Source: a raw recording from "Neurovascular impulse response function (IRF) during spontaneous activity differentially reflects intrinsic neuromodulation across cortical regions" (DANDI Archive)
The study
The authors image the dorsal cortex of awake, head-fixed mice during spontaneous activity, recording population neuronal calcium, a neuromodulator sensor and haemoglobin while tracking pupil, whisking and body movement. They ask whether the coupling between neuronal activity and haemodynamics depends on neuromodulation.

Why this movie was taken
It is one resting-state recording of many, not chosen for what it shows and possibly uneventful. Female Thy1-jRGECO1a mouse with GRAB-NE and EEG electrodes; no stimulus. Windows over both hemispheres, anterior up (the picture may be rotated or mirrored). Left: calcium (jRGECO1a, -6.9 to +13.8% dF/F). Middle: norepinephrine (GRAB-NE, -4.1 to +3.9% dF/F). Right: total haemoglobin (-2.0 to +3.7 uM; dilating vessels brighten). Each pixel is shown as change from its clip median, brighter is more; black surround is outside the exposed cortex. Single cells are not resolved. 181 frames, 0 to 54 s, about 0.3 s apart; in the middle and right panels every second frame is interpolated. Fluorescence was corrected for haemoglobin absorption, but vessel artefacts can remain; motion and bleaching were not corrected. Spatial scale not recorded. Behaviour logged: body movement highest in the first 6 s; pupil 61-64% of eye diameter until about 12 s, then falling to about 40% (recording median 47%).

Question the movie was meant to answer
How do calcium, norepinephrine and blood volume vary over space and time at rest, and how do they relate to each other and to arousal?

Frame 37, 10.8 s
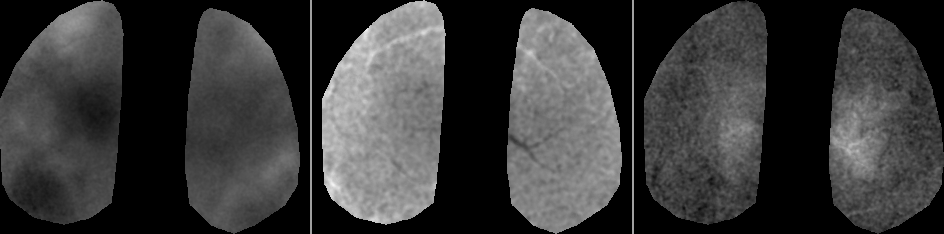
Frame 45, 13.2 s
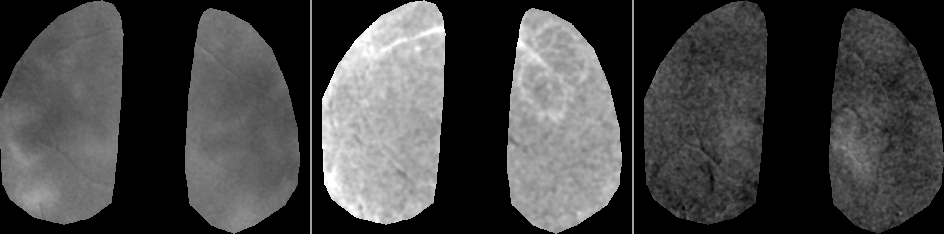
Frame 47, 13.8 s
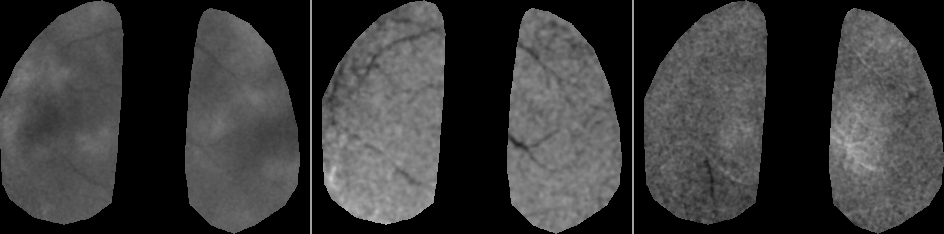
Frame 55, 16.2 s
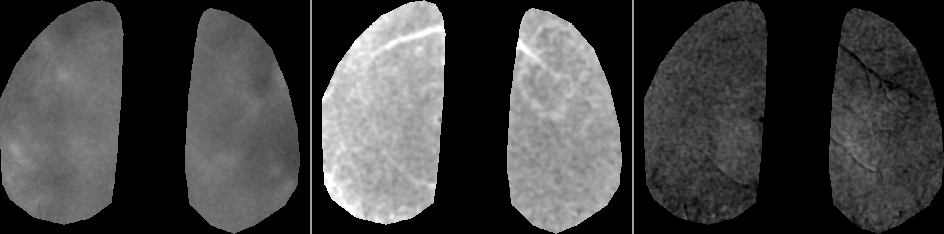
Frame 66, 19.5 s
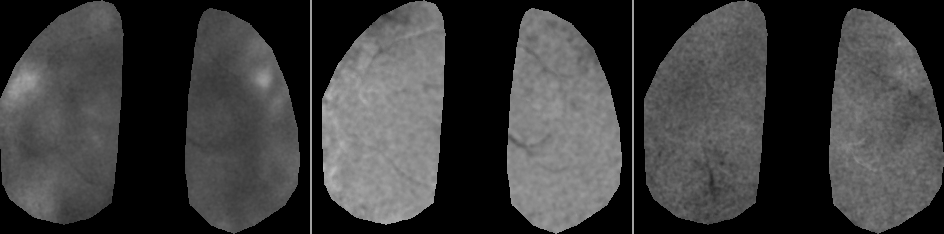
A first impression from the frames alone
GRAB-NE carries faint regional patches that sometimes match local calcium bursts and silences. Seen: GRAB-NE is locally higher over the anterolateral calcium burst at 32.4 s, faintly so over the lateral burst at 21.6 s, and along the lateral rim beside the 45.0 s burst. It is locally lower near silent lateral cortex at 30.6 s and near the quiet medial patch at 10.8 s. The match is not constant: at 35.4 s strongly firing lateral cortex is dim in GRAB-NE, and the deeply silent patch at 33.9 s has no counterpart. The rim is also bright at 3.0 s, so an edge effect contributes, and medial blood is raised at 10.8 s. The notes explain sensor structure mainly by haemoglobin. Inference: a second component might exist, such as activity-linked flavoprotein autofluorescence, spectral leak from jRGECO1a, or local modulation of noradrenergic terminals.

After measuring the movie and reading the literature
Norepinephrine picture partly copies calcium, probably leaked light
In all five recordings tested, from four mice, local patches in the norepinephrine picture follow local calcium within about a third of a second at about 5% of its size, which is most likely light leaking from the red calcium dye, although the control that would prove this was not available.

The control that would settle the cause, a jRGECO1a mouse with an inert green sensor, was not among the movies; what follows separates what is seen from what is inferred.

The reader noticed that the norepinephrine sensor sometimes brightens over firing cortex and dims over silent cortex, and sometimes does not. The pixels bear this out. Without the cortex-wide signal, local GRAB follows local calcium at zero lag in five of five movies from four mice (r 0.27 to 0.36). In the main movie time-shifted data stay within 0.07. Across the five, GRAB was raised in 138 of 159 frames with strong local bursts and lowered in 95 of 120 with strong local silence. The match in single frames is uneven, as reported: good at 21.6, 32.4 and 45.0 s, reversed at 35.4 s.

The kinetics narrow the cause. The response peaks with calcium, is roughly linear, amounts to about 5% of the calcium change, and is absent by 0.6 s. A simulated sensor decaying over 0.75 s would still be visible then. Flavoprotein fluorescence would build through the following second. Pixel noise is excluded, because calcium 20 to 32 pixels away gives the same slope.

This is what optical leak should look like. A published jRGECO1a and GRAB microscope with the same excitation lines was calibrated at about 3 to 9% jRGECO1a contribution under blue light and left uncorrected. That these recordings share that rig is my inference; the source paper could not be found.

Several measurements resist a pure leak. The response at +0.3 s is 0.19 to 0.50 of the peak, more than an instantaneous signal gives in all five movies; a small timing offset or filtering would explain it, but so would a very fast local transient. Cortex-wide fast coupling is stronger than leak (0.08 to 0.18). The published authors found that 5% overcorrects their mice. And the brightest patches, at 32.4 and 45.0 s, exceed the leak by more than twofold and are unexplained, although at 45.0 s the raw patch comes and goes within single 0.6 s steps.

Leak is also a minor part of the picture: calcium explains about 5% of local GRAB variance in the main movie, blood volume about 31%, which is why the match is inconstant. Only total haemoglobin was available, so noise shared through the haemoglobin correction is unlikely but not excluded.

So the patches are real, and one of the reader's three candidates, spectral leak, is the best supported, at about 80%. Zero-lag local coupling between these channels should not be read as norepinephrine without a crosstalk control.

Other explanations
1. Fast local norepinephrine: about 6%. For: the +0.3 s tail; decay of about 0.25 s is not excluded and 0.5 s only weakly. Against: decay of 0.75 s or more does not fit; after leak and Hb removal |r| with Ca at 0.6-4.2 s is at most 0.09 with no consistent lag. The sensor version and its off-time were not checked; about 1 s is recalled knowledge.
2. Flavoprotein autofluorescence: about 4%. Against: nothing consistent at 0.6-2 s, while corrected flavoprotein signal is held through stimulation (PMC5759369). Mutant-sensor movie: first-difference GRAB-to-HbT correlation at 1.2 s is -0.13, against +0.14 to +0.25 in 4 of 5 jRGECO1a movies and 0.00 in the fifth. One movie, with HbT as proxy: suggestive only.
3. Haemoglobin residue or noise shared through the correction: about 6% as cause of the zero-lag spike, though the main cause of slower structure. Against: local Ca-HbT r at lag 0 is -0.06 to 0.05; calcium 20-32 px away gives the same slope, 0.042-0.069 in 5 of 5, so pixel noise is excluded; calcium taken 0.3 s before and after still predicts GRAB above its shifted null in 4 of 5 (0.089-0.108 against maxima 0.063-0.081). In rec_16137892 that test was useless (null sd 0.82). Oxy/deoxy maps were unavailable.
4. Motion or edge: about 2% as general cause; real at 3.0 s (fine-scale z 5.1) but not at 32.4 or 45.0 s (-0.67, 0.30). In rec_16137802 the rim slope is double the interior (0.116 v 0.055).
5. Activity-linked pH effect on the green protein: untested, about 2%.

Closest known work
Nearest: PMC11177117 (opened). Same: jRGECO1a with a green GRAB sensor, 470/565 nm excitation, widefield awake mouse, jRGECO1a crosstalk of about 3-9%, zero-lag correlation used as check. Differs: GRAB-ACh, time courses rather than patches. Left as new here: only the demonstration in GRAB-NE recordings, with a local slope of about 5% in 5 movies.
PMC11134306 (opened, passages): two-photon GRAB-NE2h + jRGECO1a; removes bleed-through by regression between channels. Different optics, micrometre scale.
PMC12119086 (opened, passages): haemodynamic occlusion accounts for a large fraction of GRAB responses; relevant to the larger component.
PMC5759369 (opened, passages): flavoprotein time course.

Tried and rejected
- Vessel or rim artefact alone: the correlation survives masking and component removal in 5 of 5.
- Delayed NE-like response after leak and Hb: nothing consistent. rec_16137842 has a small positive response at 1.5-1.8 s (r 0.09 at 1.8 s).
- Early movement as the driver: no.
- Product of the movie making? Clip-median subtraction, smoothing and scaling act on each panel alone; time-shifted data through the same steps give no match; interpolated GRAB frames were dropped; saturation is at most 0.4%. The excerpt takes single 10 Hz frames every 0.3 s (calcium) and 0.6 s (GRAB) without averaging, so it cannot create the match but hides timing below 0.3 s. Clips are 54 s. The authors' own processing, especially the shared Hb correction, cannot be ruled out as a contributor.
- Calcium at t+0.3 s alone as noise-free predictor gave 0.042, 0.157, 0.072, 0.087, 0.067; uninformative in rec_16137892 and weak in main (null sd 0.047).
- Expression-ratio map across the two Thy1_332 recordings: maps viewed, not registered, no claim.
- One run stopped on an index error and was repeated.

